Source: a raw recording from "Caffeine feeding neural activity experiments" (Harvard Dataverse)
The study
Five starved, tethered female Drosophila were imaged in 4-min trials before, during and after drinking sucrose alone (one fly) or sucrose with 8 mg/ml (one) or 40 mg/ml caffeine (three), to follow neural activity and behaviour around feeding. Controls are pre-feeding trials and the sucrose-only fly; trials of one fly are repeated measures.

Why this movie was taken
It is a post-feeding trial of high-caffeine fly 2, starting 32.5 min after the start of its feeding trial (40 mg/ml caffeine + 8 mg/ml sucrose). All neurons express GCaMP6f and tdTomato. Top left: two-photon cross-section of the cervical connective, dorsal up (inferred), axons appearing as ellipses, paired giant fibres at the dorsal midline; green GCaMP6f (calcium), magenta tdTomato (anatomy), not motion-corrected. Top right: motion-corrected GCaMP dF/F (black 0 or less, blue 40%, red 100%, orange 200%, yellow 300%, white 400% or more), relative to this trial's own dim frames; background masked; residual motion can mimic signal, mainly at edges. Bottom: synchronised side view on an air-supported ball, head right. 243 frames, 0.986 s each, 0-239.5 s, each averaging 16 scans; the camera is averaged likewise, so steps blur. Two-photon scale 0.48 µm/px across; side-view scale unknown.

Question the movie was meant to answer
What activity, if any, occurs in the connective during this trial, where and when, and how does it relate to the fly's visible behaviour?

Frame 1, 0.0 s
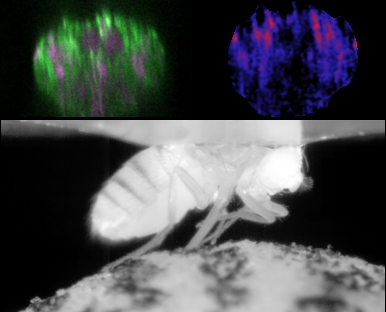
The cervical connective is the fly's neck cable. Descending axons carry brain commands through it to the leg, wing and abdominal circuits of the ventral nerve cord, while ascending axons report body state and ongoing actions back to the brain. Spikes let calcium into these axons and brighten GCaMP6f, whose signal rises quickly but outlasts the spikes by up to seconds; tdTomato marks the axons regardless of activity. The trial asks how this traffic runs, and how it tracks behaviour, half an hour after the fly began its caffeine-sucrose feeding trial.

At the outset, activity appears modest and roughly bilateral. Dorsolateral axon groups on both sides sit about 40-100% above their own dim baseline, while the midline and much of the ventral connective stay near it. The hottest spots at the lateral rims could be residual motion. The two giant fibres, large dorsal profiles carrying tdTomato but little GCaMP signal, show no clear rise, so nothing suggests escape drive.

The fly stands with its hind and middle legs reaching the ball, its forelegs folded beneath the head with their tarsi trailing back among the middle legs, and its proboscis apparently retracted. Its legs are fairly sharp despite averaging, arguing against vigorous walking. The folded forelegs could mean a held posture or a pause in grooming. The abdomen is full, consistent with a recent meal, but without a pre-feeding view that is only a guess, and no caffeine effect can be read yet.

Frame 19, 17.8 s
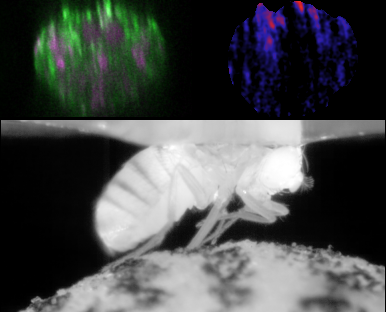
The connective carries a sustained, paired signal, adds a brief flare at three small dorsal sites, and then quietens, while the fly moves its abdomen but does not walk. One dorsal axon group on each side, lateral to the giant fibres, stays active with its brightest axons near 100%, peaks at about 14-16 s, then weakens by 17.8 s as the broader lateral signal also fades. Left and right match closely, suggesting shared input, but this cannot show whether the axons are descending or ascending. The giant fibres show no rise.

At 14.8-16.8 s three compact sites at the dorsal margin, one on each side and one near the midline, flare together. The connective does jump dorsally by about 4 µm, perhaps pushed by the body, but near 10-11 s. The flare comes some 4 s later and is bright in raw GCaMP6f, so it is probably activity in a separate axon set rather than motion.

The abdomen flexes down toward the ball, with dips at about 12, 15 and 18 s and partial recoveries between, while the forelegs hold their posture and the ball only rocks slightly. The paired signal persists through the first dips, so it is probably not a simple command for each one; postural drive or arousal is possible.

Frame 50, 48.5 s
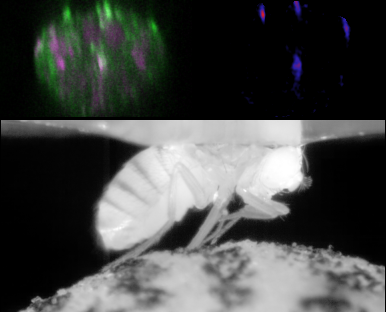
The connective hands activity between separate axon groups, which argues against one overall arousal signal. At 21.8-23.8 s the three dorsal sites flare again, above 100%, with weaker signal at the lateral margins and ventrally, while the paired groups are silent. At 22.8 s a faint rounded body lies below the abdominal tip in a single frame, most likely an excreted drop falling away. The flare may therefore relate to visceral or terminal-segment control, as command or feedback, although the flare at 15.8 s had no visible drop.

By 27.7 s almost everything is quiet. The paired groups return from about 30 s and peak near 35 s, as the fly lifts and extends its abdomen with a small foreleg shift, then fade by 40 s as the abdomen settles. That signal may accompany postural adjustment, as command or feedback.

A compact midline axon group below the giant fibres then activates almost alone at 40-42 s, also in raw GCaMP6f, and again from about 47 s. Only near 48.5 s does the dorsal trio join it. The abdomen stays low throughout, so this midline traffic has no obvious behavioural partner. The ball does not turn, and the giant fibres show no rise.

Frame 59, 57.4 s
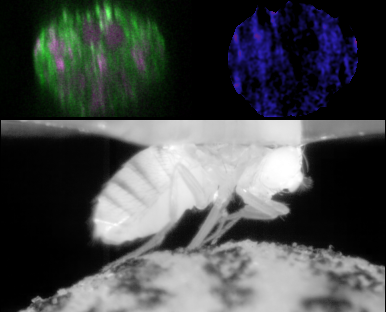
The connective switches from the dorsal trio to the broad paired pattern, with near-silence between them, and the abdomen lifts as the paired pattern builds. The trio and the midline group still signal at 49.5 s, with the midline group slightly stronger, but fall near baseline by 52-53 s, a drop compatible with GCaMP6f decay once firing stops. In raw GCaMP6f the two outer dorsal sites and the midline group also dim. The central dorsal site stays bright, so its brightness alone was weak evidence of activity.

A weak lateral rise at 50.5-51.5 s accompanies a slight drawing-in of the abdomen. At 53.4 s the abdomen drops sharply toward the ball, the deepest dip so far, while the connective is almost silent. That dip therefore needs little sustained traffic here; relaxation of lifting muscles or circuits within the nerve cord could produce it. Ventral and lateral-rim axons then brighten, and by 57.4 s both dorsolateral sides sit modestly above baseline as the abdomen rises and extends. This resembles 33.6 s and strengthens the postural link, though command and sensory feedback remain inseparable at one-second sampling.

The giant fibres and nearby midline stay dark, arguing against uniform brightening. The legs shift only slightly and the ball does not turn.

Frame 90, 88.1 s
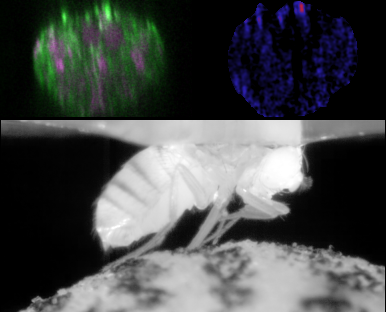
The two axon systems can act together as well as alternate, so they are not held in a strict switch. The paired groups rise from about 61 to 67 s as the abdomen lifts. At 67.3 s the dorsal trio's outer sites exceed 100% over that moderate paired activity while the abdomen curls toward the ball, blurred by movement, and within two seconds the paired signal is gone.

The abdomen is raised again from about 71 s, and the paired groups return in two pulses, near 74 and 78 s. They are split by a dip at 76.2 s, exactly when the abdomen briefly drops toward the ball, and the second pulse comes with a fresh lift. Signal and lift thus match within about a second, strengthening the link, though lifting drive, muscle effort and load feedback remain possible.

By 83.1 s the abdomen has lowered partway, the paired signal is near baseline and the trio stands almost alone, bright in raw GCaMP6f too. After a weak paired return around 85 s, the trio's outer sites fade by 88.1 s and the central one outlasts them. The abdominal tip now points down and looks narrower, perhaps from extending the terminal segments. The ball does not turn, and the giant fibres show no rise.

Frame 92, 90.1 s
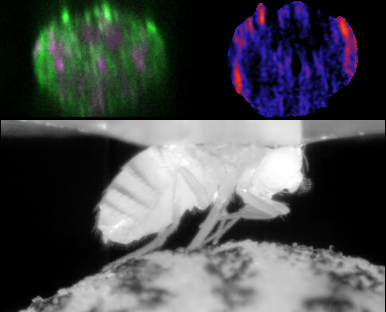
Axons along both lateral margins of the connective switch on together within about two seconds, out of near-silence. The rise starts weakly at 89.1 s and by 90.1 s exceeds 100% in strips on both sides, while the paired dorsolateral groups nearer the giant fibres stay weak. This looks like recruitment of a more lateral set of axons. Rim signal is vulnerable to residual motion, but raw GCaMP6f also gains a compact bright spot at one dorsolateral margin and brightens along the opposite side, so part of it is probably calcium.

The abdomen lifts slightly and draws in its pointed tip, mostly by 89.1 s, yet the lateral signal keeps growing. That lag could come from sensory feedback, continued firing or slow GCaMP6f build-up. Lateral-rim signal also preceded the abdominal rise at 57.4 s, supporting a link to posture.

The trio's two outer sites strengthen together with the margins, while its central site stays level. The outer pair therefore shares drive that the central site receives only in part. The ball does not turn, and the giant fibres show no rise.

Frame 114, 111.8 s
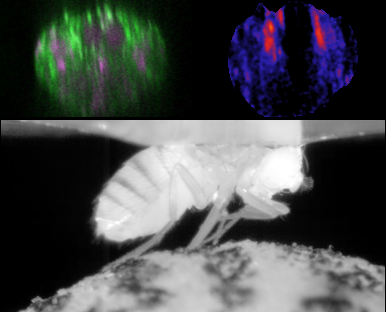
The connective returns to its paired pattern, and over this stretch the signal follows abdominal height closely. By 94.0 s the lateral-margin strips have mostly faded and the dorsolateral axon groups beside the giant fibres are active on both sides. The abdomen, already slightly raised, lifts and extends further by 99-101 s as the paired signal strengthens. Both drop by 103-105 s and stay lower at 107.9 s, then both recover by 111.8 s, when raw GCaMP6f also brightens beside the giant fibres.

The paired signal appears before the later part of the lift, so feedback from the finished posture is an incomplete explanation. A descending postural drive fits, but so would ascending signals of early muscle tension or load.

As the abdomen starts to fall, the dorsal trio flares at 101.9-103.9 s, its outer sites most strongly. The trio and the paired groups thus change in opposite directions here, again suggesting different jobs.

During the low phase one side of the paired groups outlasts the other, so the two sides are not perfectly locked. The midline below the giant fibres shows only a faint blip, the giant fibres stay dark, and the ball barely moves.

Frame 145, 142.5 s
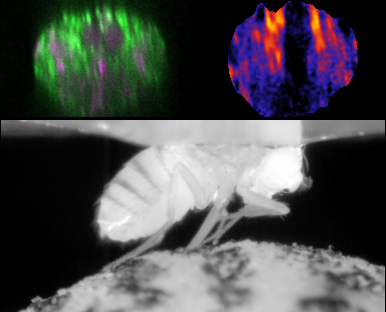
The paired dorsolateral axons build to their strongest signal so far, and the climb starts with an abdominal lift. They first follow the abdomen: both are low at 116-118 s, both recover by about 120-122 s and both subside from 126.7 s. The dorsal trio's outer sites then flare at 128.7-130.6 s, and by 131.6 s the paired groups are almost silent.

From 132.6 s the abdomen lifts and extends while the paired groups switch on, all within about four seconds. The abdomen then draws in but stays raised, and the signal keeps climbing to 142.5 s, past 200% in places, spreading laterally and ventrolaterally. Raw GCaMP6f brightens too, so this is probably mostly calcium, though the hottest rim spots may include motion. The later climb, with the abdomen held steady, outlasts GCaMP6f's rise time and implies sustained or increasing firing. It fits holding effort, tonic drive or internal state better than movement itself.

The forelegs come into slightly different alignment, too small a change to explain such broad recruitment convincingly. The midline and giant fibres stay largely dark and the ball does not turn, so this resembles neither locomotor nor escape drive. Caffeine cannot be credited without the controls.

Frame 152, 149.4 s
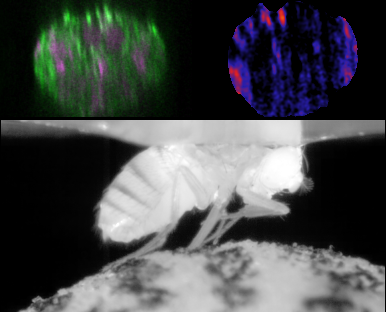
The paired dorsolateral axons wind down from their peak and the lateral-margin axons take over, repeating the separation seen at 90.1 s. After 143.5 s the paired signal shrinks over about five seconds: its broad lateral spread is mostly gone by 146.5 s, while the cores beside the giant fibres persist, one side longer than the other, until nearly dark at 149.4 s. That is slow for GCaMP6f decay alone, so firing probably tapered, with some axons stopping before others.

The lateral margins dip by 147.5 s, then strengthen on both sides while the paired cores keep fading, so the two signals are not one drive rising and falling. The dorsal trio's outer sites flare at 145.5 and 149.4 s, close to the margin peaks. Raw GCaMP6f again gains a compact spot at one dorsolateral margin, supporting real calcium despite possible rim motion.

The abdomen sags slightly at 144.5-147.5 s, as the paired signal falls, which fits the link to lifting. It is raised again by 149.4 s with the cores nearly dark, so abdominal height alone does not set the signal; effort, tonic drive or internal state still matters. The giant fibres show no rise and the ball does not turn.

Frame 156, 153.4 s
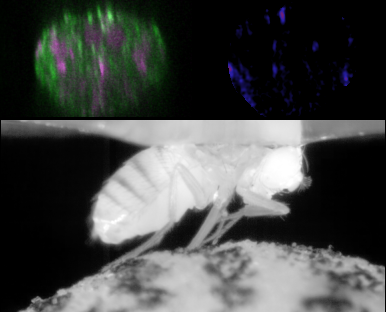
The connective falls almost silent as the abdomen extends, so this postural change does not need sustained firing in the paired dorsolateral axons. The lateral-margin signal is already weaker by 150.4 s and falls through 153.4 s, leaving remnants low on both sides. The weak ventral signal vanishes and the two dorsal sites fade, the one nearer the midline lasting longer. This gradual, staggered decline probably combines tapering firing with GCaMP6f decay, rather than all axons stopping at once.

The abdomen reaches further back, mostly between 150.4 and 152.4 s, while the paired groups stay near baseline. Earlier extensions accompanied a rising paired signal, so this mismatch weakens a fixed command for extension. Relaxation of flexor muscles, circuits within the nerve cord or passive body pressure could extend it. The margin activity preceded this movement and may relate to it, but one example cannot show cause.

The giant fibres stay dark, and the legs and ball hold still.

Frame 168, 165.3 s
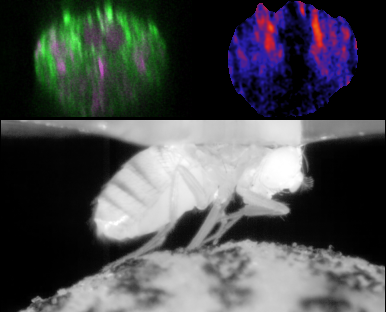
The connective goes from near-silence through brief dorsal activity to a strong paired burst, as the fly lowers its abdomen and then lifts it. By 157.4 s almost all axons are at baseline while the abdomen curls toward the ball, so this movement also starts without the paired groups. At 159.3-161.3 s the trio's two outer sites flare without the central one, while the abdomen stays low with its tip pointed. Raw GCaMP6f brightens there too. They also accompanied the curl at 67.3 s, so they may relate to flexion, but here they follow its onset, which fits feedback or holding effort better than a trigger.

By 163.3 s these sites fade and the abdomen starts lifting over only weak, scattered signal. By 165.3 s it extends and the paired dorsolateral groups approach 200%, with raw brightening on both sides. The paired signal thus often accompanies lifting but, given 153.4 s, is not required for extension. Caffeine's role remains untestable here. Giant fibres show no rise; legs and ball stay still.

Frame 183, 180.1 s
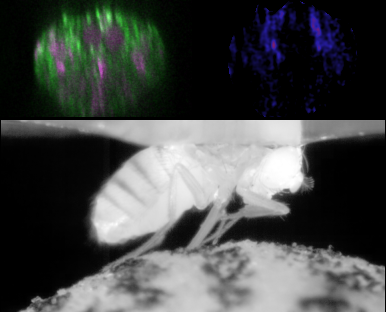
The paired dorsolateral axons peak and then wind down, and their activity follows abdominal lift better than abdominal extension. The abdomen rises to its highest position of the trial so far at about 168 s, and the signal spreads laterally until 170.2 s, when the cores beside the giant fibres reach about 200%. As the abdomen lowers, the cores weaken by 172.2 s and are faint by 174.2 s. A partial return on both sides builds to 179.1 s around a small lift. By 180.1 s the abdomen has lowered and reached further back, and the cores are weak again. As at 153.4 s, extension occurs without strong paired firing, so these axons may relate more to effort against gravity, as command or load feedback, though the movements are small.

The dorsal trio's outer sites flare together at about 166 and 171 s, the second time just before the abdomen comes down. One of them, at the dorsolateral margin, outlasts its partner and the cores through 175.2 s and is bright in raw GCaMP6f, so shared drive does not mean identical firing. The giant fibres show no rise; the ball does not turn.

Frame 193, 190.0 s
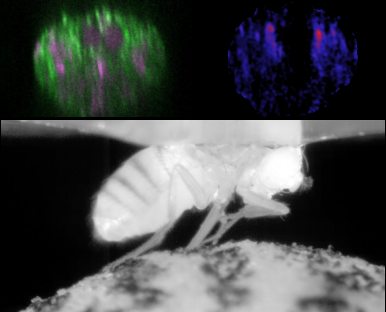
The paired dorsolateral axons shut down and then restart, and their strongest return again coincides with abdominal lifting. From weak activity at 180.1 s they fall silent by 183.1-185.1 s. In that silence the abdomen draws in slightly and its tip narrows, so this small movement does not need the paired groups.

By 187.0 s the abdomen has extended and lifted a little, with only weak signal at the lateral margins and in one dorsolateral group. At 188.0 s the abdomen draws in and its tip dips, yet that weak signal persists. By 190.0 s the abdomen has lifted again, the cores on both sides exceed 100% in places, and raw GCaMP6f brightens bilaterally, supporting real calcium.

Margin axons and one core lead the full paired burst, suggesting staggered recruitment under partly shared drive. The pattern still fits lifting effort, as command or load feedback. The giant fibres show no rise; legs and ball stay nearly still.

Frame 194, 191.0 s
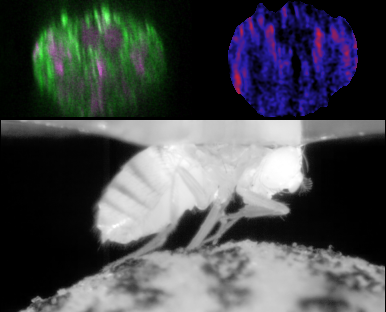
The connective moves from a paired dorsolateral burst to its broadest activity pattern so far, while the abdomen reverses its lift. Within one second, lateral-margin axons on both sides reach about 100% or more, and weak signal spreads into ventral axons and toward the usually silent midline. The cores beside the giant fibres stay active but gain little, so the new activity is mainly recruitment outside them. Raw GCaMP6f brightens at the margins and compact dorsal sites, supporting some real calcium. However, such rapid, near-uniform weak brightening could also come from the connective shifting through the imaging plane; the margins and dorsal sites are better evidence.

The abdomen draws in and its tip turns down. Persistence of the cores may be GCaMP6f decay from the lift or continued effort, while the wider rise could be movement feedback or arousal. The giant fibres show no distinct rise, and legs and ball stay still, so this is not evident walking or escape drive.

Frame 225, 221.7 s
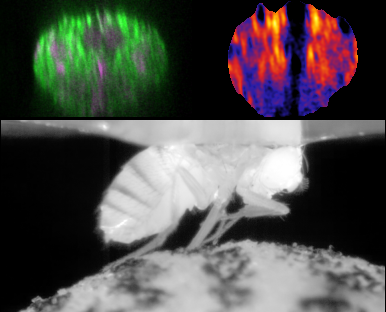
The paired dorsolateral axons cycle through another burst and pause, the fly excretes, and then the connective enters its strongest and widest activation so far. By 196.0 s the cores exceed 100% with the abdomen lifted and extended. At 200.9 s the abdomen has curled down and the cores are fading. At 202.9-203.9 s a clear drop hangs from the abdominal tip, and it is gone by 204.9 s. The lateral margins and the dorsal trio's outer sites switch on at 203.9-205.9 s, as the cores bottom out. With the likely drop at 22.8 s, this suggests that margin and trio axons can accompany excretion, though they also flare without a drop.

The cores return at 206.8-209.8 s as the abdomen lifts and extends, then strengthen from 216.7 s and approach 300% in places at 221.7 s, with recruitment reaching both margins. The abdomen meanwhile holds its height and draws in, so lifting effort alone explains this poorly; a broader arousal or motor state is more likely. From 216.7 s the feathery arista also draws toward the face, an antennal movement.

tdTomato stays nearly constant, so most of the rise is calcium. The midline stays dark and the giant fibres gain only weak signal that could spill from the cores. The ball only rocks slightly.

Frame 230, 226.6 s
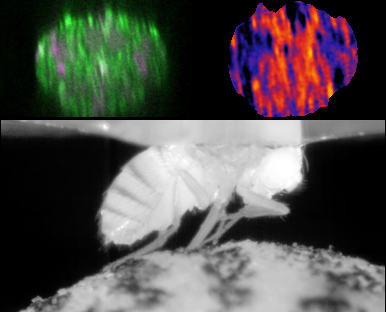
The connective's activation sweeps from the paired dorsolateral axons into ventral, giant-fibre and midline axons, something no earlier burst did. The ventral third, still weak at 222.7 s, passes 100% at 224.7-225.6 s, when nearly the whole cross-section is above baseline. Two compact ventrolateral sites rise faster still. Both giant fibres climb with them, to about 130% by 225.6 s. Their GCaMP6f more than doubles while their tdTomato changes by about a tenth, so this is real calcium rather than a plane shift. The midline group that was active around 40-50 s comes last, rising through 226.6 s. Meanwhile the lateral axons and cores fall.

This order runs across the cable over several seconds, so it reflects staggered recruitment rather than conduction along axons. A shared brain or cord drive is likely; caffeine-triggered release from calcium stores is more speculative. In locusts, spreading depolarization stays within neuropil and does not enter connectives (PMC5579280), so it could act here only indirectly.

The antenna moves with the wave: the arista folds back until it disappears against the face at 224.7-225.6 s, far beyond its earlier range, and begins to return at 226.6 s while the head stays still. The abdomen barely changes and no step or jump follows, so a purely abdominal explanation no longer fits.

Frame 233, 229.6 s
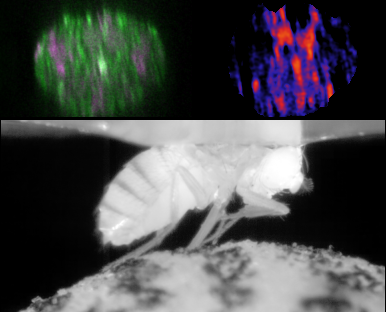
The broad activation subsides into a few lasting axon sites, including the giant fibres. Lateral and most ventral axons keep falling and are near or below about 40% by 229.6 s, while the giant fibres, the midline group and a compact ventrolateral site on each side remain around 70-110%. The midline group peaks only at 227.6-228.6 s, about three seconds after the ventral and giant-fibre peaks. The staggered decline fits firing ending at different times, with GCaMP6f decay.

The dorsal patches sit on the large, tdTomato-rich giant-fibre profiles and are present in raw GCaMP6f, so these are most likely the fibres themselves, although dim resting GCaMP6f exaggerates the ratio and neighbouring signal may spill in. One giant-fibre spike normally drives the leg jump muscle within a millisecond (PMC12115834), yet no jump-like leg extension appears. A slow calcium elevation, subthreshold depolarization or failed output is therefore as plausible as escape spiking.

As activity wanes, the feathery arista swings forward again, from hidden at 225.6 s to nearly its usual position by 228.6-229.6 s, and the abdomen extends slightly. The antenna thus folds and unfolds on the same timescale as the wave, suggesting a shared head-and-body motor state. The ball stays nearly still.

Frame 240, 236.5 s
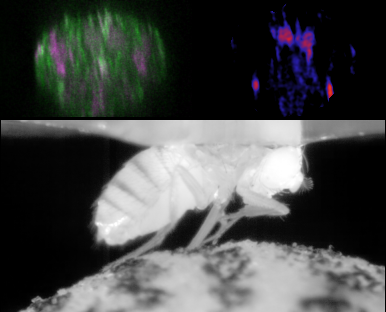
The connective drains back toward baseline at different rates, leaving the two giant fibres and one compact ventrolateral axon site on each side. The midline group, still near 100% at its centre at 231.6 s, is faint by 236.5 s and dims in raw GCaMP6f. The giant fibres fall slowest in proportion: they take about 8-12 s to halve, whereas ventral axons halve in about 3 s. The ventrolateral sites fall from a higher peak and differ in strength; raw GCaMP6f there supports real calcium.

Decay over several seconds outlasts GCaMP6f's own kinetics, so calcium is probably clearing slowly or some firing continues. In large giant-fibre axons, low surface-to-volume ratio would slow clearance. That fits residual calcium better than escape spiking, and no jump follows, though neighbouring axons could still contribute.

A brief, widespread rebound at 231.6 s accompanies a small, blurred abdominal draw-in. tdTomato changes by only a few percent there while GCaMP6f in the dorsolateral axons gains about a third, so renewed firing is likelier than a plane shift. The arista stays forward, and by 236.5 s the abdomen is slightly extended with little paired activity; the ball barely moves.

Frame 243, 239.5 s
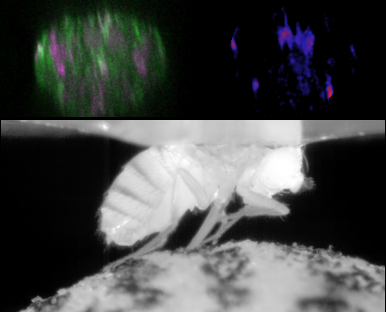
The connective keeps draining after the wave as one lateral-margin axon site switches on. The giant-fibre signal sinks from about 100% at its brightest at 236.5 s to mostly 40-100%, and weak ventral signal thins. Such slow, smooth decline, with no leg jump, favours residual calcium over renewed escape spiking. The ventrolateral sites fade unevenly, one still above 100% at its centre.

The margin site strengthens stepwise from 237.5 to 239.5 s, and raw GCaMP6f brightens there while tdTomato barely changes, supporting real calcium despite rim motion. Meanwhile the abdomen draws in, mostly by 238.5 s. Margin signal also accompanied drawing-in at 90.1 and 191.0 s, but here it is largely one-sided, and command and feedback remain inseparable.

The trial ends with the fly still standing. Across it, paired dorsolateral activity often, but not reliably, accompanied abdominal lifting. The late wave coincided instead with a marked folding and release of the antenna and little abdominal movement. Whether caffeine contributed to that wave needs this fly's pre-feeding trials and the sucrose-only fly.

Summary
The cervical connective carries descending commands and ascending reports between the brain and ventral nerve cord, and GCaMP6f reports the slow calcium trace of that firing. For most of the trial, separable axon groups took turns. Paired dorsolateral axons beside the giant fibres were active in bouts (about 3-16, 35, 64-67, 74-79, 99-102, 133-143, 165-171 and 196-200 s). A dorsal trio flared for 3-4 s at a time (including 15.8, 22.8, 68.3, 102.9, 160.3 and 205.9 s), the lateral margins at 90.1, 148.5, 192 and 205 s, and a midline group alone at 40-42 s. Between bouts the connective fell nearly silent (53.4, 157.4 s). The fly stood throughout, lifting, curling and extending its abdomen, and released a drop at 203 s and probably at 22.8 s. From about 207 s the paired signal grew to its strongest level (220 s). Activity then passed into ventral axons and giant fibres (223.7-225.6 s) and last the midline (228 s), while lateral axons dimmed. It drained by 239.5 s.

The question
The movie answers this partly. It clearly shows where and when activity occurs: mostly bilateral, grouped bouts, near-silence and a late, sequential wave with slow decay. The relation to behaviour is moderate. Before the wave, paired activity rose with abdominal height (r about 0.47), with the signal level with the lift or up to about 2 s behind it, and hardly followed extension. It still climbed with the abdomen held steady (137-143 s), and the abdomen extended without it (153.4 s). The wave coincided with the antenna folding against the face (224.7-225.6 s) and releasing (by 229.6 s), but with no walking or jump; the ball only rocked slightly. Command and feedback cannot be separated at one sample per second. Five other trials, from three other flies both fed and unfed, showed no comparable wave, with at most 10% of the connective above 100% against 43% here. That does not isolate caffeine, because this fly's pre-feeding trials and the sucrose-only fly were not seen.

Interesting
1. The wave crossed from dorsolateral to ventral, giant-fibre and midline axons over seconds. tdTomato stayed nearly constant, so I am confident it is calcium, but not of its cause. It may be staggered recruitment by a shared motor state that also folds the antenna, or caffeine-triggered store release. Insect spreading depolarization is reported not to enter connectives (PMC5579280). Voltage imaging, antennal tracking and ryanodine-receptor knockdown would test these.

2. The giant fibres rose with the wave (about 130% at 225.6 s) and fell slowest in proportion, without a jump. Slow calcium clearance from large axons is plausible; dim baseline or spill-in could exaggerate it. I am fairly sure they are the giant fibres. Giant-fibre-specific GCaMP with electrophysiology would distinguish residual calcium from spiking.

3. Margin axons and the dorsal trio strengthened as the paired groups weakened, and both were active around the drops at 22.8 and 203 s. They may belong to visceral or terminal-abdominal pathways, but they also flared without a drop (90.1 s), so I am unsure. Imaging more excretion events, plus optogenetic activation and silencing, would test it.

